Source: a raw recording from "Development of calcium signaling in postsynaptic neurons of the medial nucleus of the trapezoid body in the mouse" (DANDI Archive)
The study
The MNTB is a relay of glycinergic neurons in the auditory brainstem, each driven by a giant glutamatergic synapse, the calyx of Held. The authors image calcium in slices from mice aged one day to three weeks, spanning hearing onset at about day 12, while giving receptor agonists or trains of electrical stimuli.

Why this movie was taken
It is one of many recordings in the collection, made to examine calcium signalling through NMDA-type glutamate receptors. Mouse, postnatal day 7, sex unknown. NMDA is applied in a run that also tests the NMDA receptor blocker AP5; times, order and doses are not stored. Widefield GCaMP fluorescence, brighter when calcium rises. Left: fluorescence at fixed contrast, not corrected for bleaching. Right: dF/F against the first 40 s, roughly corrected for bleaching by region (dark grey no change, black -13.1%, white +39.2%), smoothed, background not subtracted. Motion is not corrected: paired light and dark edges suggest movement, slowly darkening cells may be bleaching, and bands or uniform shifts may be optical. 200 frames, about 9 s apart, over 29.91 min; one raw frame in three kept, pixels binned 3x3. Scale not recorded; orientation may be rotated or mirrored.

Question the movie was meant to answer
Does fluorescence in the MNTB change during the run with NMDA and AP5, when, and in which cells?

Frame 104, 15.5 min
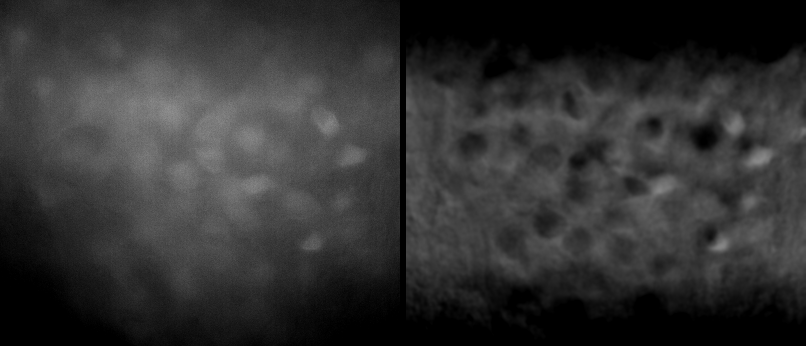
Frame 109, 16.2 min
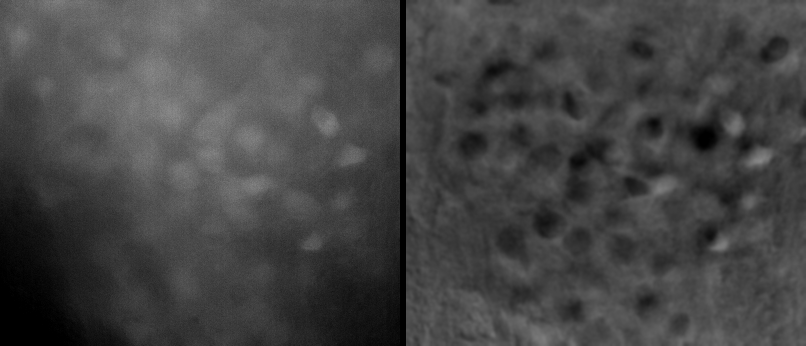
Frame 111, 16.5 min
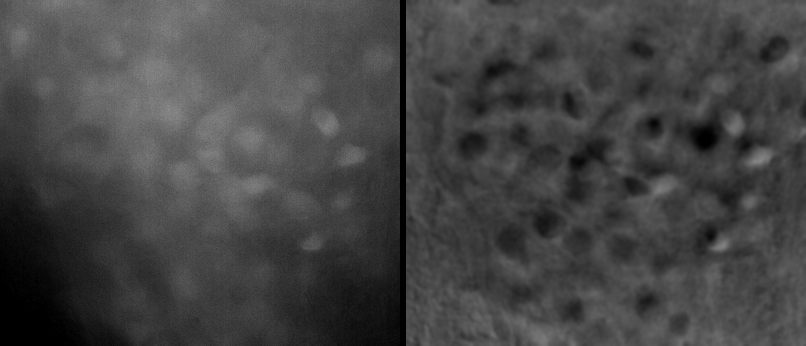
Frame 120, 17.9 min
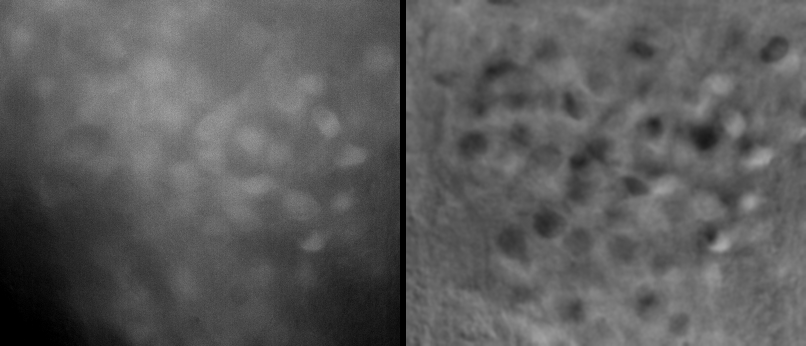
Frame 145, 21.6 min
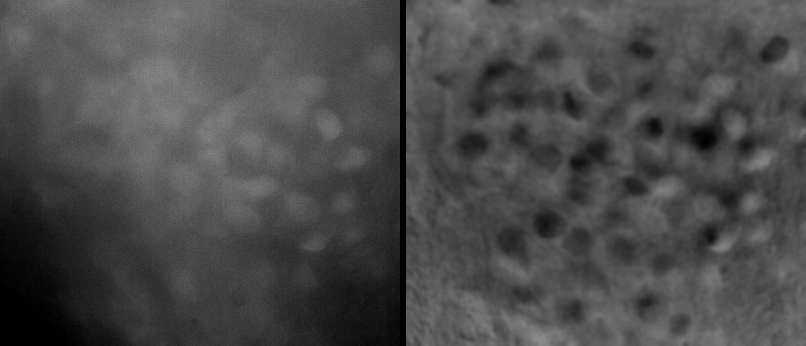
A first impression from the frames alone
The second rise has a different spatial pattern from the first and is not soma-led. Seen: during the first rise the cell-rich centre gained about twice as much per step as one flank, and many somata filled as bright discs. The rise from about 16.6 min, roughly a quarter as large, lifts centre, flank and dark discs by similar amounts (5-7%). The discs keep their contrast, and only a few side cells gain more. Inference: a scaled-down NMDA response, whether partly blocked or desensitised, should keep roughly the first pattern. A flatter pattern suggests another source, such as neuropil, glia, afferent axons or deep cells if they carry indicator, or an intrinsic optical or illumination change. Focus loss between the events is the main rival, because blur alone would flatten the map.

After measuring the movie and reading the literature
Second calcium rise largely repeats the first, smaller
In one newborn mouse brainstem slice, a small second brightening that looked like a different, diffuse signal proved to have nearly the same coarse layout as the first response at about one fifth of its size, and about half of the cell-sized spots measured brightened more than their surroundings.

What could not be tested comes first. Drug times are not stored, the movie has no calcium-insensitive channel, and the focal plane changed between the rises (fine structure r 0.38), so the same cells cannot be followed through both. All that follows rests on one pair of rises in one slice; the other NMDA-AP5 run opened shows no comparable second rise (0 of 1).

The second rise is real: it begins near 16.4 min, peaks near 18 min, and is 21% of the first. The reader's numbers partly reproduce. Centre exceeds left flank about twofold only in the single step from frame 22 to 23 (8.4 against 3.9%). Over the whole first rise it is 32.9 against 23.7%, and in the second 7.0 against 5.7%. The contrast between the events came mostly from comparing one step with a whole rise, in a panel referenced to the first 40 s.

Measured as absolute light gain, the second rise is 0.219 of the first, within 20% of that in 29 of 30 patches. The coarse maps correlate at 0.90 (bootstrap 0.82-0.95), better than with resting brightness (difference 0.09-0.43), which weighs against a lamp change. Two cautions apply. Coarse fading maps beside the event match the first map as well (0.95, 0.91), so the likeness is not specific to a drug response. And widefield haze blurs somata together with nearby processes.

At cell scale, 23 of 44 discs gain over their surroundings, 11 lose and 10 do not change. In intervals without an event, 0-5 of 43-47 gain. The disc share of local gain is 0.037-0.054 against 0.044-0.049 in the first rise, but it varies from 0.001 to 0.131 across three other slices, so this is support rather than proof. Cell bodies therefore take part, though most of the light in both rises is diffuse.

Against a strict scaled copy: the fine map is about twice as uneven as predicted (SD 3.07 against 1.57) and correlates with the first at only 0.25-0.31, even after blurring. Focus change could do this; so could cell-selective attenuation. Of three very bright discs, two dim through the event and one gains, so no rule is visible.

Inference: a smaller second activation of largely the same indicator-bearing tissue (about 75%). AP5, washout and run-down are candidate causes, none tested. The nearest opened paper, PMC13679670, already reports NMDA responses reduced by AP5; a shared coarse layout adds little. The dark discs in dF/F probably mark where cells had been in focus. Logged drug times and a stable focal plane would settle the rest.

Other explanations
1) Lamp or optical gain step (about 6%). For: the field flickers in bands; resting brightness still correlates with map 2 at 0.69. Against: map 1 fits better (bootstrap interval excludes zero), standardised weights +1.44 for d1, -0.60 for brightness; slow rise and decay; 11 discs lose while 23 gain. No calcium-insensitive channel to close it.
2) A source different from event 1, such as neuropil, glia or afferent axons (about 10%). For: most gain is diffuse; fine maps differ. Against: near-uniform ratio in 29 of 30 patches, disc gains in 23 of 44, and GlyT2-Cre restriction, which does not exclude glycinergic axons or dendrites.
3) Focus or tissue movement (about 4% as cause of the rise). For: about 1 px shift during it; one disc gain (y152,x278) largely persists. Against: a 57-unit mean rise over the field reverses while the shift continues. It probably shapes the fine map.
4) Cell-selective second response (about 10%, as an addition to the main explanation). For: two very bright discs, (y125,x329) and (y156,x353), dim smoothly with no step. Against: the third disc with contrast above 80, (y244,x312), gains; gain against contrast r=-0.14; after baseline correction only 4 of 44 lose more than 3 units.

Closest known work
Nearest opened: PMC13679670. Same preparation, agonist and blocker, and reports an NMDA response reduced by AP5; it averages in-focus cell ROIs and, in the passages read, does not compare response maps. What remains beyond it is only a one-movie check that two rises share a coarse layout, which is expected. PMC6233507 (opened, selected passages): calcium-dependent NMDA receptor desensitization in cortical neurons, one possible cause of a smaller response; not MNTB, not spatial. PMC5823956, FISSA (not opened, abstract opening only): out-of-focus light from neuropil and other cells contaminates ROI signals in vivo. PMC10172132 (not opened, abstract opening only): background contamination in widefield calcium imaging.

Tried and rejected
Display exponent 1.2. Resting-brightness (illumination) model as main cause: outperformed by map 1. No-event controls for discs: 5, 0, 3 gains. Blurring map 1 by up to 8 px: did not reproduce the fine map of event 2; r rose only from 0.25 to 0.31. Fading maps as map controls: those next to event 2 match map 1 (0.95, 0.91), against specificity; late ones do not (0.12, -0.56), but these have small means (35 and 4.4 units) and may carry lamp flicker, so they are weak controls. Regional onset order: not resolved at 9-s sampling. Sister run: no comparable second rise. rec_16244125 gave a disc share of 0.001 while the field rose 11%, against treating disc share as a fixed signature; registration or focus not checked there.
Processing: averages of 2-7 frames, non-rigid registration and 15-30 px blur were used. Blur and haze can inflate the coarse correlation; they are less able to make absolute ratios uniform in 50 px patches without 15 px blur. Local registration or focus drift could make individual disc gains, so the count is judged against no-event intervals processed identically. One raw frame in three is kept, which does not affect minute-long events.

